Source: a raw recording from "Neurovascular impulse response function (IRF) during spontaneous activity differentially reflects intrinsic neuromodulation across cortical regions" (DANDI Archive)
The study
The authors image the dorsal cortex of awake, head-fixed mice through cranial windows during spontaneous activity, and ask whether the coupling between neuronal activity and haemodynamics depends on neuromodulation.

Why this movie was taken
It is one resting-state recording of many, not chosen for what it shows, so it may be uneventful. Female Thy1-jRGECO1a mouse Thy1_306, implanted cannula (no drug is mentioned), window over one hemisphere, anterior up, though the picture may be rotated or mirrored. Left: neuronal calcium (jRGECO1a). Middle: norepinephrine (GRAB-NE). Right: total haemoglobin, i.e. blood volume from reflectance; dilating vessels brighten. All show the same field as change from each pixel's clip median (brighter more, darker less), so absolute levels are lost. Single cells are not resolved; fluorescence is corrected for haemoglobin absorption, but vessel artefacts can remain; motion and bleaching are uncorrected. 181 frames cover 0-54 s, 0.3 s apart; in the middle and right panels every other frame is interpolated. Spatial scale not recorded. No stimulus. Pupil, whisking and body movement were recorded alongside; pupil goes from 46 to 29% of eye diameter (recording median 39).

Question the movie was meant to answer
How do calcium, norepinephrine and blood volume vary over time and across the cortex at rest, and how do they relate to each other and to arousal?

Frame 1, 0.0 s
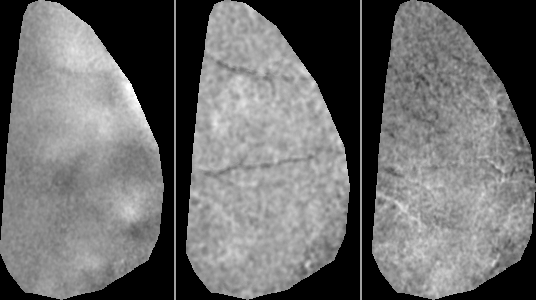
The dorsal cortex of this awake mouse couples three systems: pyramidal neurons, whose population calcium jRGECO1a reports; noradrenergic axons, which in cortex come from the locus coeruleus and release the norepinephrine that GRAB-NE detects; and pial and parenchymal vessels, whose dilation raises total haemoglobin. From other work, local firing usually dilates arterioles with a lag of about a second, while norepinephrine, which rises with arousal and pupil size, can constrict vessels and alter that coupling. With no stimulus, the experiment asks how these signals covary spontaneously.

At this moment, neuronal activity is regionally uneven. Calcium is above its clip median in frontal cortex, along the anterolateral margin and in a compact posterolateral patch, possibly in sensory cortex, while central and neighbouring lateral areas sit lower. Norepinephrine is nearly uniform, as diffuse release would give, and about 1% above its clip median everywhere, when the reported pupil is also above its recording median; because bleaching is uncorrected, an early high level alone does not prove high release. The dark branching lines there are probably residual vessel absorption. Blood volume follows a different map, somewhat low anteriorly and higher posteriorly, with several branching vessels carrying more blood than their median. This mismatch with calcium could reflect haemodynamic delay, earlier activity or vasomotion; one frame cannot separate them.

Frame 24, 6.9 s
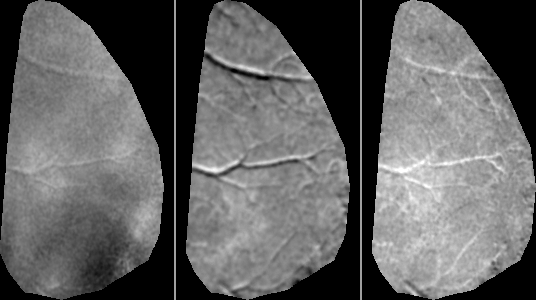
Cortical neurons change their regional pattern within about a second, while blood vessels swing more slowly and across the whole hemisphere. Calcium rises in posterolateral cortex near 1.5 s and laterally again near 3.6 s, then falls below its median there by 4.5 s as a compact posterolateral patch stays active. By 6.9 s the low lies posteriorly. These look like spontaneous local bouts of activity.

Norepinephrine dips at 1.2 s, peaks at 2.4 s at nearly 2% above its median, most in an anteromedial patch, stays raised to 3.6 s and falls below its median by 4.8 s. Blood volume is low at 0.6 s, close to its median at 2.4-3.0 s despite that peak, slightly low again at 3.6-4.2 s, then climbs to a posteriorly strong maximum at 6.0 s and is already subsiding now. Because filling follows the norepinephrine fall, relief of constriction would fit, but delayed neurovascular drive or vasomotion could also explain it, and one cycle cannot decide.

Paired light and dark vessel edges in the norepinephrine panel show slight brain movement, so those lines are not purely absorption, as I suggested earlier.

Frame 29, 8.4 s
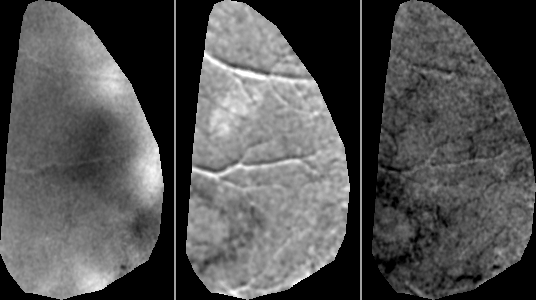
Norepinephrine is rising again as blood volume collapses across the hemisphere, an opposite pairing like that at 0.6 s. GRAB-NE is near its median at 7.2-7.8 s, then climbs broadly by 8.4 s, with the same anteromedial patch strongest. Total haemoglobin, however, has been falling steadily since its 6.0 s maximum and ends low everywhere, most deeply posteromedially, where even fine branches hold less blood. Because most of the fall precedes the broad norepinephrine rise, norepinephrine-driven constriction might deepen it but probably did not start it; waning of the earlier dilation or a shared arousal change could. The reversed vessel edges suggest slight brain movement, and the posteromedial GRAB-NE dip, matching the blood-volume low, may be a haemoglobin-correction residue.

Neurons follow a faster, local course: calcium rises laterally at 7.2 s, peaks in a posterolateral focus at 7.5 s and fades by 8.1 s. By 8.4 s central-lateral cortex is low while the lateral margin is active. Blood volume shows no absolute focal rise, but the posterolateral focus loses less blood than the hemisphere by 8.4 s, as a local dilation riding on a global fall would give.

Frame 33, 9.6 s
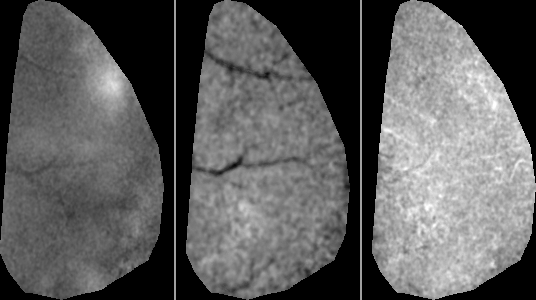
Blood vessels refill across the hemisphere while norepinephrine is still high, which weakens the idea that norepinephrine alone held them constricted. GRAB-NE stays raised to 9.0 s, strongest in the anteromedial patch, then drops to about its median or below by 9.6 s. Total haemoglobin is already recovering by 9.0 s, earliest along the anterolateral side and last posteromedially, and ends high with fine branches standing out. The lateral calcium activity at 8.4 s may have driven the early part by neurovascular coupling, but the hemisphere-wide spread suggests a shared vascular or arousal influence as well. The norepinephrine fall is fast for this kind of sensor, and posteromedial GRAB-NE now turns high with blood volume there, supporting a haemoglobin residue.

Neurons quieten over much of cortex by 9.0 s, while activity extends laterally from a medial-central patch until 9.3 s. By 9.6 s it has faded and a new anterolateral focus is active.

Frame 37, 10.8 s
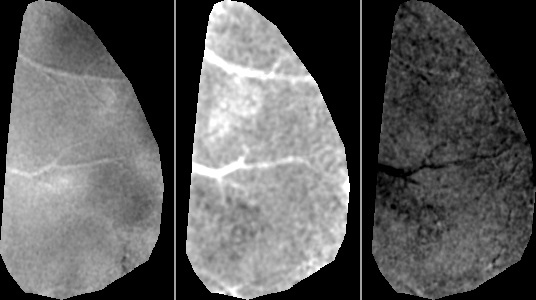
Blood drains from the whole hemisphere again, reaching the lowest volume so far only about 2.4 s after the last low, and norepinephrine rises late in the fall. Total haemoglobin is nearer its median by 10.2 s, before GRAB-NE rises across the cortex by 10.8 s, again strongest anteromedially. This second case of blood volume falling first weakens norepinephrine as the trigger, though 0.6 s sampling limits the timing. The large medially thickening vessel, probably a draining vein, loses blood with the tissue, so passive emptying, perhaps movement-related, may contribute alongside arteriolar constriction.

That vessel brightens in GRAB-NE and calcium as it empties, probably from leftover haemoglobin absorption, so part of the apparent norepinephrine rise may be artefact. The anteromedial patch may share it, since its tissue also loses more blood than the hemisphere average, as it did at 8.4-9.0 s when the patch was bright.

Neuronal activity switches from anterolateral to posterolateral cortex by 9.9 s, reaches the posterior margin at 10.2 s, then reappears anterolaterally. By 10.8 s it is broad but weaker, strongest medially, with frontal cortex quiet.

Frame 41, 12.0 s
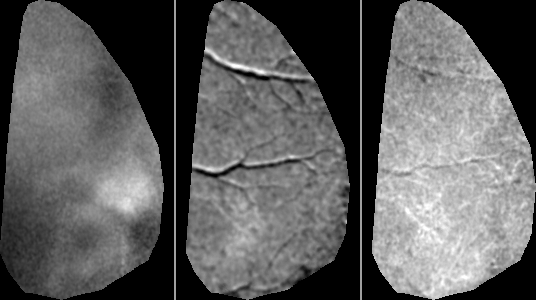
Blood refills the hemisphere before norepinephrine falls, as at 9.0 s, so washout of norepinephrine is unlikely to start the recovery. By 11.4 s total haemoglobin is back near its median posteriorly while GRAB-NE stays broadly raised, with the anteromedial patch still strongest. By 12.0 s blood volume is high, most in the fine posteromedial vessels, and GRAB-NE has dropped to its median or below. The medial trunk of the presumed draining vein fills after the tissue, as expected if small upstream vessels lead, although edge reversal shows the brain has shifted slightly. Low-to-high swings repeating about every 2.4 s are faster than typical vasomotion (near 0.1 Hz), so movement or undersampled breathing may contribute.

Neurons shift activity from small lateral foci at 11.1 s to the posterior margin at 11.4 s, then lateral cortex at 11.7 s. By 12.0 s it concentrates in a strong posterolateral focus, probably sensory, while posteromedial cortex quietens. Blood volume peaks elsewhere, so no local neurovascular response is evident yet.

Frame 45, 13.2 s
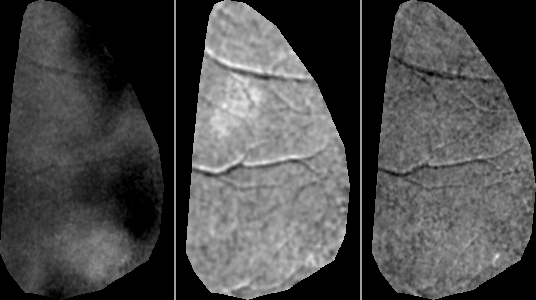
Blood volume falls across the hemisphere for a third time in this rhythm, and norepinephrine again rises afterwards. By 12.6 s total haemoglobin has dropped, most in anterior cortex, while GRAB-NE is still near its median. At 13.2 s GRAB-NE is broadly raised, strongest in the anteromedial patch, but blood volume falls little further, so norepinephrine looks more like a follower than a trigger. Both signals repeating about every 2.4 s strengthens the suspicion of a shared movement, breathing or correction component, although the patch may hold real local release.

Neurons pass activity from the posterolateral focus to the lateral margin at 12.3 s. Calcium is broader and weaker at 12.6 s, when brain movement sharpens the vessel edges, and strong again laterally at 12.9 s. Most cortex then goes quiet by 13.2 s, sparing a posterior patch. About 1.2 s after the posterolateral focus, blood volume shows no focal increase there; the global fall may hide one.

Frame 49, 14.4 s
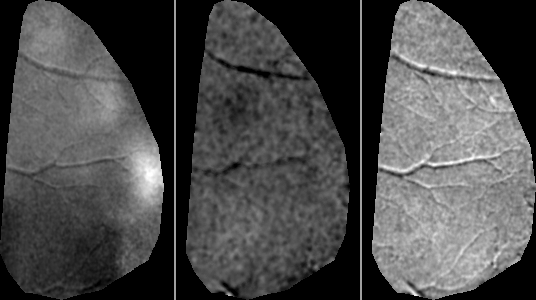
Blood vessels refill once more while norepinephrine is still raised, extending the roughly 2.4 s rhythm, although this filling is only about half as large as at 9.6 and 12.0 s. Total haemoglobin is back near its median by 13.8 s and modestly raised across the hemisphere at 14.4 s, when GRAB-NE has fallen to its lowest level so far. The anteromedial patch, strongest when norepinephrine was high, is now darker than its surroundings although blood volume there only matches the rest. It swings more in both directions, suggesting denser sensor expression, stronger local release or uneven haemoglobin correction. The drop within about 0.6 s is still fast for norepinephrine clearance, and the sharp paired vessel edges at 13.8 s show brain movement, so artefact may contribute.

Lateral neurons go from deeply quiet at 13.2 s to strongly active. Activity first recovers medially and posteriorly at 13.5 s, then a lateral focus appears at 14.1 s and intensifies at the margin by 14.4 s as posterior cortex quietens. Such switching probably reflects synchronised pauses and bouts of firing. The blood-volume rise is too widespread, and starts too early, to be a response to that focus.

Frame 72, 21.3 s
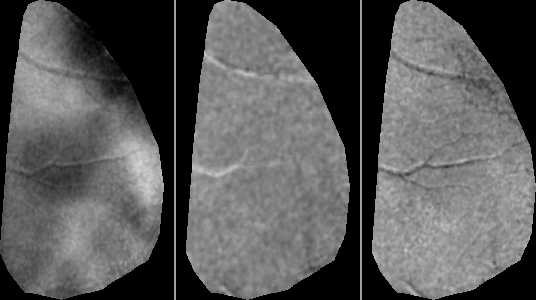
Blood volume and norepinephrine stop moving in opposition, and the earlier rhythm weakens. At 16.8 s, where another filling phase was due, total haemoglobin is only slightly low while GRAB-NE is modestly high, with the anteromedial patch again strongest. Blood volume then climbs to a hemisphere-wide peak at 19.8 s, when GRAB-NE is about at its median, and both fall together by 20.4 s. GRAB-NE also drops at 17.4 and 18.6 s without matching blood-volume peaks. By 21.3 s both are near their medians, and the main vessels show opposite contrast, as absorption residue would give. A fixed 2.4 s cycle, as I implied earlier, therefore does not hold, and neither does a fixed norepinephrine-to-vessel relation.

Neuronal activity slides posteriorly along the lateral margin by 15.6 s, and much of cortex is quiet at 17.4-18.0 s, deepest laterally. At 18.3 s a broad posterolateral bout fires beside silent anterolateral cortex, narrowing to two posterolateral foci at 18.9 s, and activity is widespread at 20.1 s. By 21.3 s anterolateral cortex has gone quiet while the lateral margin stays active. Blood volume dips in that quiet region too, but it was active 1.2 s earlier, so simple delayed dilation does not explain the match.

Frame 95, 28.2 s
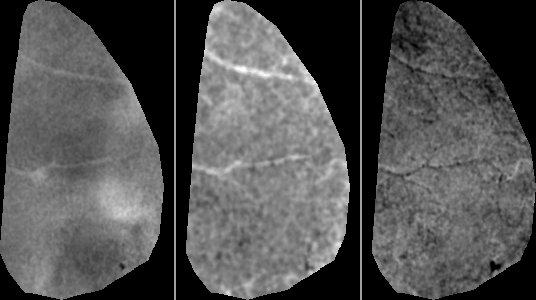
Blood vessels make one of the larger swings so far, filling across the hemisphere by 27.0 s and emptying by 28.2 s, as norepinephrine goes from low to high. The pairing is not fixed, however: at 25.8 s total haemoglobin is reduced through central and lateral cortex while GRAB-NE is also low. Blood volume can therefore fall without a visible norepinephrine rise, which argues against norepinephrine as its only cause and against a purely inverted haemoglobin residue. The anteromedial patch again swings both ways, darker at 22.5 and 27.0 s and modestly brighter now.

Neurons fire in an anterolateral focus at 22.5 s, and blood volume is raised nearby at 23.7-24.6 s. This is the first local match with a plausible neurovascular delay, though one instance is weak evidence. Activity returns there at 24.6 s, moves to the lateral margin by 25.8 s and is posterolateral now. The broad calcium rise at 27.0 s accompanies peak blood volume and sharp vessel edges, so movement or imperfect correction may inflate it.

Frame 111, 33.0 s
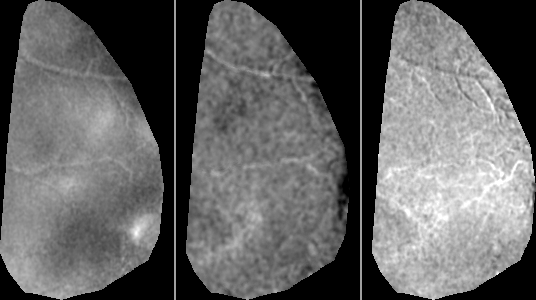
Pyramidal neurons fire their strongest bout so far, and arteries supplying that region appear to dilate about 1.5 s later, the best candidate yet for neurovascular coupling. After lateral cortex goes deeply quiet at 29.7 s, the whole posterior third falls silent at 30.9 s with a sharp edge. Activity then erupts laterally at 31.2 s, moves to a broad posterolateral zone at 31.5 s and engages most of the hemisphere at 31.8 s. The bout shrinks to small posterolateral foci by 32.1 s and mainly a marginal one by 33.0 s.

Blood volume, high at 30.6 s, is low at 31.8 s. At 33.0 s it is high, most in a vessel branching inward from the lateral margin, probably a middle cerebral artery branch, and in tissue extending medially. The presumed vein is still dark at 31.8-32.1 s before this branch stands out, fitting arterial filling first. The whole hemisphere fills too, however, and paired vessel edges at 32.4 s show movement, so a shared component remains.

Norepinephrine goes from low at 31.2 s to a broad surge at 31.8 s, together with the calcium peak and the blood-volume low, and is back near its median by 32.4 s. A real arousal pulse would fit, but so brief a peak with bright vessels may also be partly haemoglobin residue.

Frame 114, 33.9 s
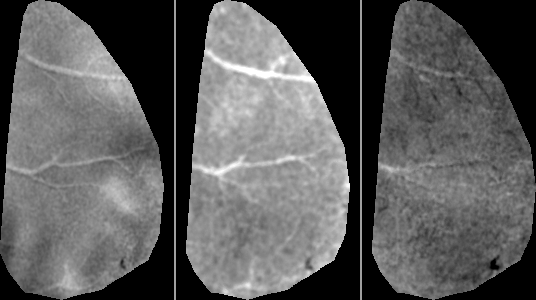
Arterial filling ends first while the large presumed vein stays full, so the dilation may be passing downstream. The inward branch from the lateral margin loses its blood-volume peak by 33.6 s, as the vein's medial trunk stands out. By 33.9 s total haemoglobin is low over most of the hemisphere, deepest anteriorly and posteriorly; a central band near that branch is relatively spared, perhaps because earlier local activity prolonged dilation there.

Norepinephrine rises broadly from its median at 33.0 s and is already high at 33.6 s, when blood volume has only slipped from its peak and is still above its median. Most of the emptying therefore comes with or after the norepinephrine rise, unlike the falls at 8.4 and 10.8 s, and constriction by norepinephrine would fit this one, though 0.6 s sampling cannot fix the order. The anteromedial patch goes from dark to bright. The vein trunk is now bright in both signals, so my account of its GRAB-NE brightening as residue from emptying is incomplete; movement or overcorrection may add to it.

Lateral neurons fire across a broad zone at 33.3-33.6 s. By 33.9 s a central-lateral region falls quiet while posterolateral, anterolateral and posterior foci remain active, faster than blood volume can follow.

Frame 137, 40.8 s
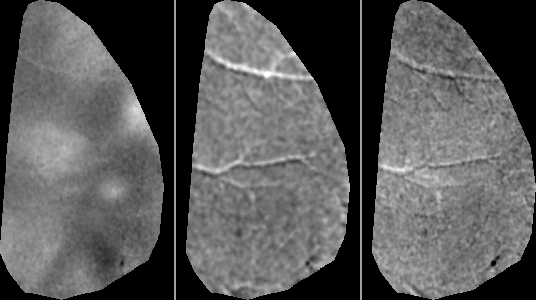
Blood vessels reach their lowest volume so far, and norepinephrine is high throughout. Total haemoglobin is about 1.8 uM below its median at 34.2-34.8 s, with GRAB-NE raised broadly and most in the anteromedial patch, where blood volume is lowest too. That coincidence suggests residual haemoglobin signal in the patch. Both signals relax by 35.4-36.3 s.

Neurons fire strongly through the low: frontal cortex and the lateral margin light up at 34.5 s, so global blood volume and neuronal activity are briefly opposed. Calcium is quiet through much of cortex at 36.3 s, a compact posterolateral bout follows at 36.9 s, and activity rises posteriorly at 37.2 s as anterolateral cortex falls silent until 38.7 s. Central-medial neurons then fire a bout at 39.6 s that rivals the one at 31.5-31.8 s, while norepinephrine sits at its median, so this bout shows no accompanying surge. By 40.8 s it has faded to a weak patch, with lateral-margin and small posterolateral foci active.

The posterolateral focus gains a little blood relative to the hemisphere by 37.8 s. Anteromedial volume is raised from 38.4 s, before the large bout, and by 40.8 s only slight filling persists in small branches near its site, weak evidence for delayed dilation.

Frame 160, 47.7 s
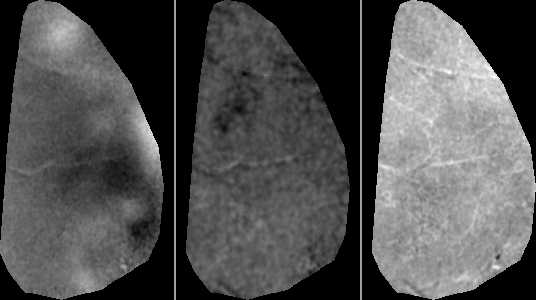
Cortical neurons fire their most vigorous series of bouts, and one is followed by clear local filling. Activity spreads over the anterior and lateral hemisphere at 41.1-41.4 s. At 43.2 s the lateral margin fires while anterolateral cortex is silent; by 45.3 s that silent area holds a strong focus. The lateral margin fires intensely at 45.6 s, central-medial cortex at 46.2 s as the lateral margin goes silent, and then the same central-medial cortex falls deeply quiet at 46.8 s. By 47.7 s only lateral-margin and frontal activity remains.

Blood volume stays higher near the anterolateral focus of 45.3 s than in the hemisphere at 46.8-47.4 s, about 1.5-2 s later, as delayed dilation would give. The 43.2 s bout has no such response.

Hemisphere-wide, total haemoglobin is high at 44.4 s as GRAB-NE falls well below its median, low at 45.6 s as GRAB-NE rises moderately, and high by 47.4 s with GRAB-NE low. Relief of constriction would fit, but both are low at 46.2 s, and swings within about a second also suit a breathing or correction component. The anteromedial patch darkens while its own blood volume is high, at 44.4 and 46.8-47.4 s, so a locally inverted haemoglobin residue is likely.

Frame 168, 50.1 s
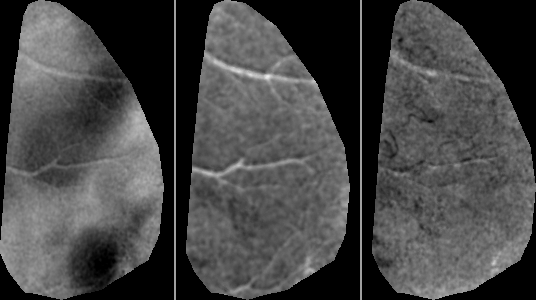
Pyramidal neurons now fall silent in sharply bounded territories, as if local networks pause together while their neighbours keep firing. Activity passes from posterior foci at 48.6 s to a posterolateral patch at 49.2 s, and at 49.5 s anterolateral cortex fires beside a silent medial patch. By 49.8 s calcium is low through central cortex and in a lateral island between active zones. At 50.1 s the island has recovered, the central silence reaches the anterolateral margin, and a compact posterior region, possibly visual cortex, has dropped deeply. Such pauses resemble the synchronised silences known from low arousal, and the pupil's reported shrinkage would fit, though the frames do not show arousal.

Norepinephrine and blood volume briefly rise together: GRAB-NE climbs from its lowest level of the clip so far at 48.0 s to slightly above its median at 48.6 s and is low again at 49.2 s, while total haemoglobin rises and falls with it above its median. This counterexample again breaks any strict opposition, although reversing vessel contrast leaves that brief pulse doubtful. Blood volume then falls by 49.8 s and is low now, with fine medial vessels emptiest. It does not map onto the silent territories, which are too recent to judge.

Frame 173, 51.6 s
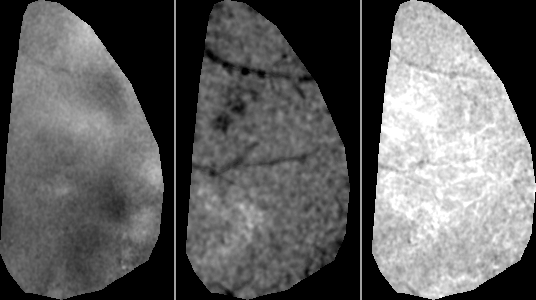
Blood vessels refill the hemisphere after a deep low, and the refilling map loosely follows recent neuronal activity. Total haemoglobin bottoms out medially at 50.4 s, recovers by 51.0 s, earliest near the lateral margin while the presumed vein's trunk stays dark, and is very high by 51.6 s, most in medial-central cortex and its fine branches. Small vessels filling before the vein fits arteriolar dilation.

The central territory silent at 50.1 s fires by 50.4 s, beside a strong lateral focus; activity then holds medially through 50.7 s as the lateral margin falls silent. Blood volume peaks near that medial activity about a second later and less in frontal cortex, which had been quiet: plausible neurovascular coupling within a global rise.

Norepinephrine is highest at 51.0 s, already during refilling, and low by 51.6 s, so its fall did not start the recovery. Posteromedially GRAB-NE tracks blood volume, whereas the anteromedial patch darkens as blood volume rises there; a uniform haemoglobin residue cannot explain both.

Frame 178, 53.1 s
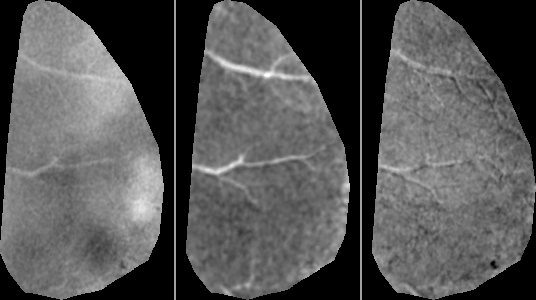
Blood drains from the cortex without a clear norepinephrine surge, so this fall resembles a dilation ending more than norepinephrine-driven constriction. Total haemoglobin, still high at 52.2 s, reaches about its median by 52.8 s and lies below it by 53.1 s, lowest posteriorly, while GRAB-NE in tissue shows little broad rise. The presumed vein trunk, dark against full tissue at 51.6 s, stands out as the tissue empties, consistent with blood passing downstream, but paired edges at 52.8 s show movement that could contribute.

The dark anteromedial and bright posteromedial GRAB-NE patterns both fade as blood volume falls, so both may be partly blood-linked residue of opposite sign, perhaps from uneven correction.

Neurons go quiet over much of cortex at 51.9 s, then fire in a compact posterolateral focus at 52.2-52.5 s. By 53.1 s activity is strongest farther anterior along the lateral margin, as a nearby posterior patch falls silent. About 0.9 s after the first focus, no local filling is evident, though it may still come.

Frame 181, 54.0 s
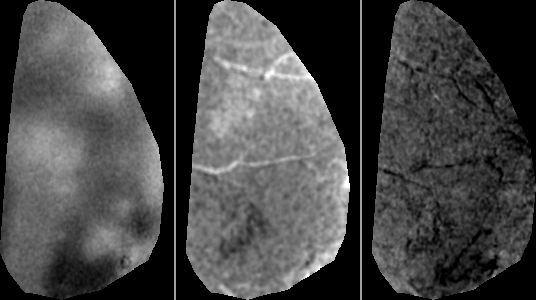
Blood continues to leave the whole hemisphere, and norepinephrine rises only modestly and only at the end of the fall. Total haemoglobin is low in tissue by 53.4 s, while GRAB-NE is still at its median, and very low by 54.0 s, deepest posteriorly and in fine branches, as GRAB-NE climbs slightly above it. Constriction could deepen the fall but probably did not start it. Sharp paired edges along all the main vessels at 53.4 s make movement a better explanation than downstream passage for the vein standing out. The anteromedial patch is now bright and the posteromedial area dark, the reverse of 51.6 s, again fitting partly blood-linked residues of opposite sign.

Neurons switch faster: an oblique posterior band fires between quiet flanks at 53.4 s, then the lateral margin and posterior cortex at 53.7 s. By 54.0 s posterior cortex is deeply silent except for a small focus, while central-medial and anterolateral groups fire. The posterolateral bout at 52.2-52.5 s has still produced no visible local filling, although its site lost less blood than the hemisphere.

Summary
Pyramidal neurons, noradrenergic axons and vessels share this cortex but vary on different scales. Neurons fired in bouts lasting a fraction of a second to about a second, switching among lateral, posterolateral, frontal and medial cortex. The largest came in the second half (31.2-31.8, 34.5, 39.6, 41.4, 45.6 and 46.2 s), and territories fell deeply silent at 13.2, 29.7, 30.9, 46.8 and 50.1 s.

Blood volume rose and fell across the whole hemisphere, mostly with periods near 3 s. It was lowest at 34.2-34.8 s and low at 10.8, 50.4 and 54.0 s, and highest at 51.6 s after peaks at 6.0 and 47.4 s. Within this, tissue that had just been active filled more than the rest about 1.2 s later. GRAB-NE drifted down by nearly 1% as the reported pupil shrank. Its fast swings tended to oppose blood volume, but only loosely (correlation -0.39), and not at 15-21 s.

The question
Partly. Calcium is regional and fast, whereas blood volume and GRAB-NE are mostly hemisphere-wide. Local neurovascular coupling is well supported: with the hemisphere-wide part removed, calcium predicts blood volume best 1.2 s later (correlation 0.39, near zero at no lag), in both halves of the clip and more weakly in another recording of this mouse. Single examples follow the bouts at 22.5, 31.5, 45.3 and 50.7 s; those at 43.2 and 52.2 s had no clear filling.

The movie does not establish that norepinephrine constricts vessels. Blood fell first at 8.4 and 10.8 s, norepinephrine rose with or before most of the fall at 33.6-34.2 s, and over the clip the fast opposition is strongest at zero lag. A control recording with a mutant sensor unable to sense norepinephrine shows similar fast opposition, so haemoglobin correction is a strong suspect. In-plane brain shift did not follow the swings; undersampled breathing remains possible.

On arousal, GRAB-NE follows the pupil in 2 s averages (correlation 0.67; 0.62 after removing the trend), including a partial recovery of both near 30-35 s that bleaching alone would not give. Noradrenergic axons do track pupil in other work (PMC10238096), but the mutant-sensor recording also follows its pupil, so this is suggestive only. Fast blood-volume swings cannot be compared with a pupil averaged over 2 s.

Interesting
1. An anteromedial GRAB-NE patch brightens when its own blood volume is low (10.8, 34.8, 54.0 s), while a posteromedial area brightens when blood volume is high (6.0, 51.6 s). Relative to the hemisphere, they correlate -0.82 and +0.93 with local blood volume, and the same signs recur in another recording of this mouse. Spatially uneven haemoglobin correction is the likeliest cause, as uneven haemodynamic occlusion is known in cortex (PMC12119086); local release is not needed. A norepinephrine-insensitive sensor in this mouse line and maps of sensor expression would test it.

2. Neurons fall silent in bounded territories beside active ones (30.9, 49.8-50.1, 54.0 s), and calcium fluctuations grow somewhat as the pupil shrinks. Local networks may enter down-states independently as arousal falls. I am fairly sure of the local lows, less of the mechanism, since levels are relative. Multi-site electrophysiology with pupil tracking could test it.

3. A branch entering from the lateral margin, probably arterial, filled before the presumed vein (32.1-33.0 s) and lost its peak first (33.6 s). Dilation may have passed downstream, but confidence is low because of movement and a single event. Motion-corrected diameter and flow imaging, with vessels identified by flow direction, could test it.

